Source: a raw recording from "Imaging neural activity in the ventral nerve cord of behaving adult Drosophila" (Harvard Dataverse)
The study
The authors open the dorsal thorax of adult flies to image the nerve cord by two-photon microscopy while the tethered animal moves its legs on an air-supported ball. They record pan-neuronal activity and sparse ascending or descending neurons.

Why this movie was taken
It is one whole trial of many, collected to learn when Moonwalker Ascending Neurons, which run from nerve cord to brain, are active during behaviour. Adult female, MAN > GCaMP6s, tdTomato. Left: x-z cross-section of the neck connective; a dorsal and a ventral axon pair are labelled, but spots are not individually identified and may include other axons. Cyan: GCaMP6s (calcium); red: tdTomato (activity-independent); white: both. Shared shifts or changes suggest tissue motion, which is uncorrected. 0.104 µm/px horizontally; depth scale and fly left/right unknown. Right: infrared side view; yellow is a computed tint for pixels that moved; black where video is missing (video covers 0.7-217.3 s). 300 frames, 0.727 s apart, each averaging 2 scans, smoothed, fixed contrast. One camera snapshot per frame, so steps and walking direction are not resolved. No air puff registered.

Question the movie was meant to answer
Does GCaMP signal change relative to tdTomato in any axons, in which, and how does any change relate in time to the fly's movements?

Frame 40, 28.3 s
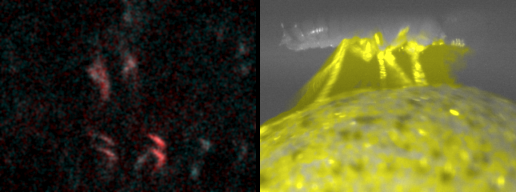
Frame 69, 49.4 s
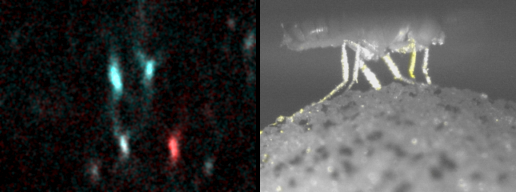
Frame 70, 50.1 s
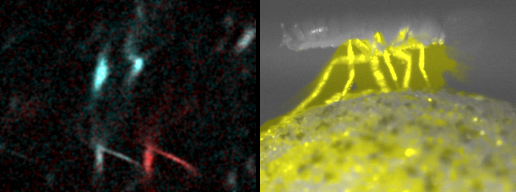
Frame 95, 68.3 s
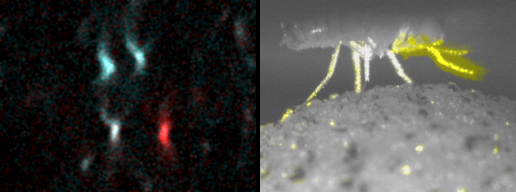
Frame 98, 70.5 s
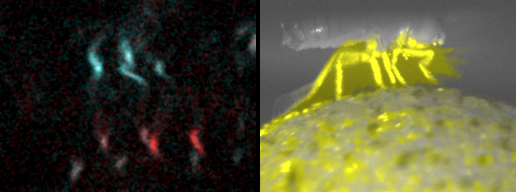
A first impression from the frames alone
Dorsal axons fall quiet both in steady walking and in standing, and are active when movement restarts or is broken up. Frames: both dorsal axons are tdTomato-dominated during uninterrupted walking (28-46 s) and late in stands (114.8, 130.1, 173.7, 210.8-217.3 s). GCaMP dominates in interrupted movement (50-67, 154-165, 191-197 s) and shortly after most restarts (116, 132, 151, 175 s). tdTomato changes far less, so shared motion explains this poorly. Neither a walking signal nor a resting signal fits both low states. Inference: the axons may report pushing, load or a change of action. Other recordings linked these neurons to ball pushing and backward walking more than forward walking (PMC10076225), so only the details may be new.

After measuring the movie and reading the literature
Fly's push-linked axons go quiet in long walks
In one fly, two nerve fibres running from nerve cord to brain fell as low during all three walks longer than 15 seconds as after long standing, but five shorter uninterrupted runs in two flies did not look quiet, and the pattern could follow from the fibres' published link to pushing the legs down on the ball.

Moonwalker ascending neurons run from nerve cord to brain. The test that would settle the first reader's inference, ball velocity with a push classifier, cannot be run on these movies, and the 'quiet in steady walking' half of the claim holds in only 3 of 8 uninterrupted runs of 8 s or more.

Those three are the long ones (20-28 s), all in one fly. There the finding is solid. In the main movie the dorsal GCaMP/tdTomato ratio is 0.106 of its high level at 30.5-45.8 s of walking and 0.110 in the final stand, with tdTomato present in both, and adding a pedestal does not separate them. The axons rise and fall together (r = 0.97) in the same layout. Motion, bleaching or contrast processing do not explain it. The five shorter runs, 8-10 s, were not quiet (medians 0.38-0.91), one of them in this movie at 83-93 s. Moving steadily, as judged by the tint, is therefore not enough to silence the axons.

Late standing is quiet in 3 of 3 stands here and 30 of 33 overall. The high signal early in stands decays with half-times of 1.7-2.0 s, so is probably carry-over. Of 73 rises, 72 fall outside full stands.

Restarting is a real correlate: 5 of 6 real starts here are followed by a rise (null 1.4), 6 of 9 and 10 of 14 in two other trials, but 2 of 12 in the last (null 2.4). It is not the whole story, since rises also come near the end of 3 of 3 long walks, as the legs are planted. A general braking signal fails: rises precede stops above chance in one movie of four.

The source paper says these neurons fire when the fly pushes down with all six legs; the later survey adds backward walking, weaker forward walking, and that pushing often occurs within walking. That predicts both quiet walks without pushes and active walks with them. I prefer it (0.65), mostly on published evidence: my ball-edge proxy was inconsistent, and my leg template lost significance in this fly once motion was regressed out (AUC 0.59, p = 0.125) though it held in the other fly (0.69 and 0.92). What is left as new is small: a resting-floor state during long walks in one fly, not discussed in the text I could read.

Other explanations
1. Signal of movement onset or change of action: for, rises follow starts in 5/6, 6/9 and 10/14 cases; against, 2/12 in trial 1823 and rises within or at the end of long runs. About 0.15 as a cause separate from pushing.
2. Braking/walk-interruption signal: for, 3 of 3 long-walk ends; against, stops of at least 3 still frames are preceded by a rise in only 2/7, 1/10, 7/14, 2/13 (null 1.6, 2.6, 3.7, 2.6), that is, above chance in one movie of four. About 0.08.
3. Backward walking or direction: not resolvable with one snapshot per frame; could explain why some uninterrupted runs are high. About 0.1 as sole cause.
4. Tissue motion, wrong axons in plane, bleaching: tdTomato stable, same layout, full recovery after the low spell, low ratio both moving and still. About 0.02.

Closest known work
PMC6197219 (opened): nearest. Same neurons and dataset; same push association and left-right covariation. Left over: the within-trial description that the ratio falls to the resting floor in long walks (3 of 3 runs, one fly).
PMC10076225 (passages opened): MANs encode pushing and backward walking more prominently, forward walking more weakly; forward walking often co-occurs with pushing. This already predicts both low walking without pushes and high walking with them. Differs: averages per behaviour, no time course in the passages read.
PMC11446846 (passages opened): BRK ascending brake neurons; different cells, halting by activation. Analogy only.
Bidaye 2014: known only through citation in PMC6197219; not opened.

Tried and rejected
Ball motion vs ratio: rho -0.15 to 0.27. Ball-streak anisotropy as speed: rho -0.18 to 0.14. Ball-edge height for push-down: inconsistent. Leg template: fails after motion regression in fly 4, holds in fly 2. Hind-leg extension index: AUC 0.61-0.73, significant in 3 of 4 movies, but affected by imperfect removal of the yellow tint. Braking: above chance in 1 of 4 movies. Ventral ratio correlates with dorsal at 0.28, 0.16, 0.61, 0.34; not interpreted, and a ventral spike near 166 s is probably a small denominator.
Display processing: two-scan averaging, smoothing and contrast clipping (about 31% zero pixels) could hide small differences between the two floors and blur onset by about one frame. They act alike in walking and standing, and cannot make GCaMP vanish for over 15 s with tdTomato present. The binary motion tint saturates, so 'uninterrupted' means ball motion in nearly every pixel, not constant speed or direction.

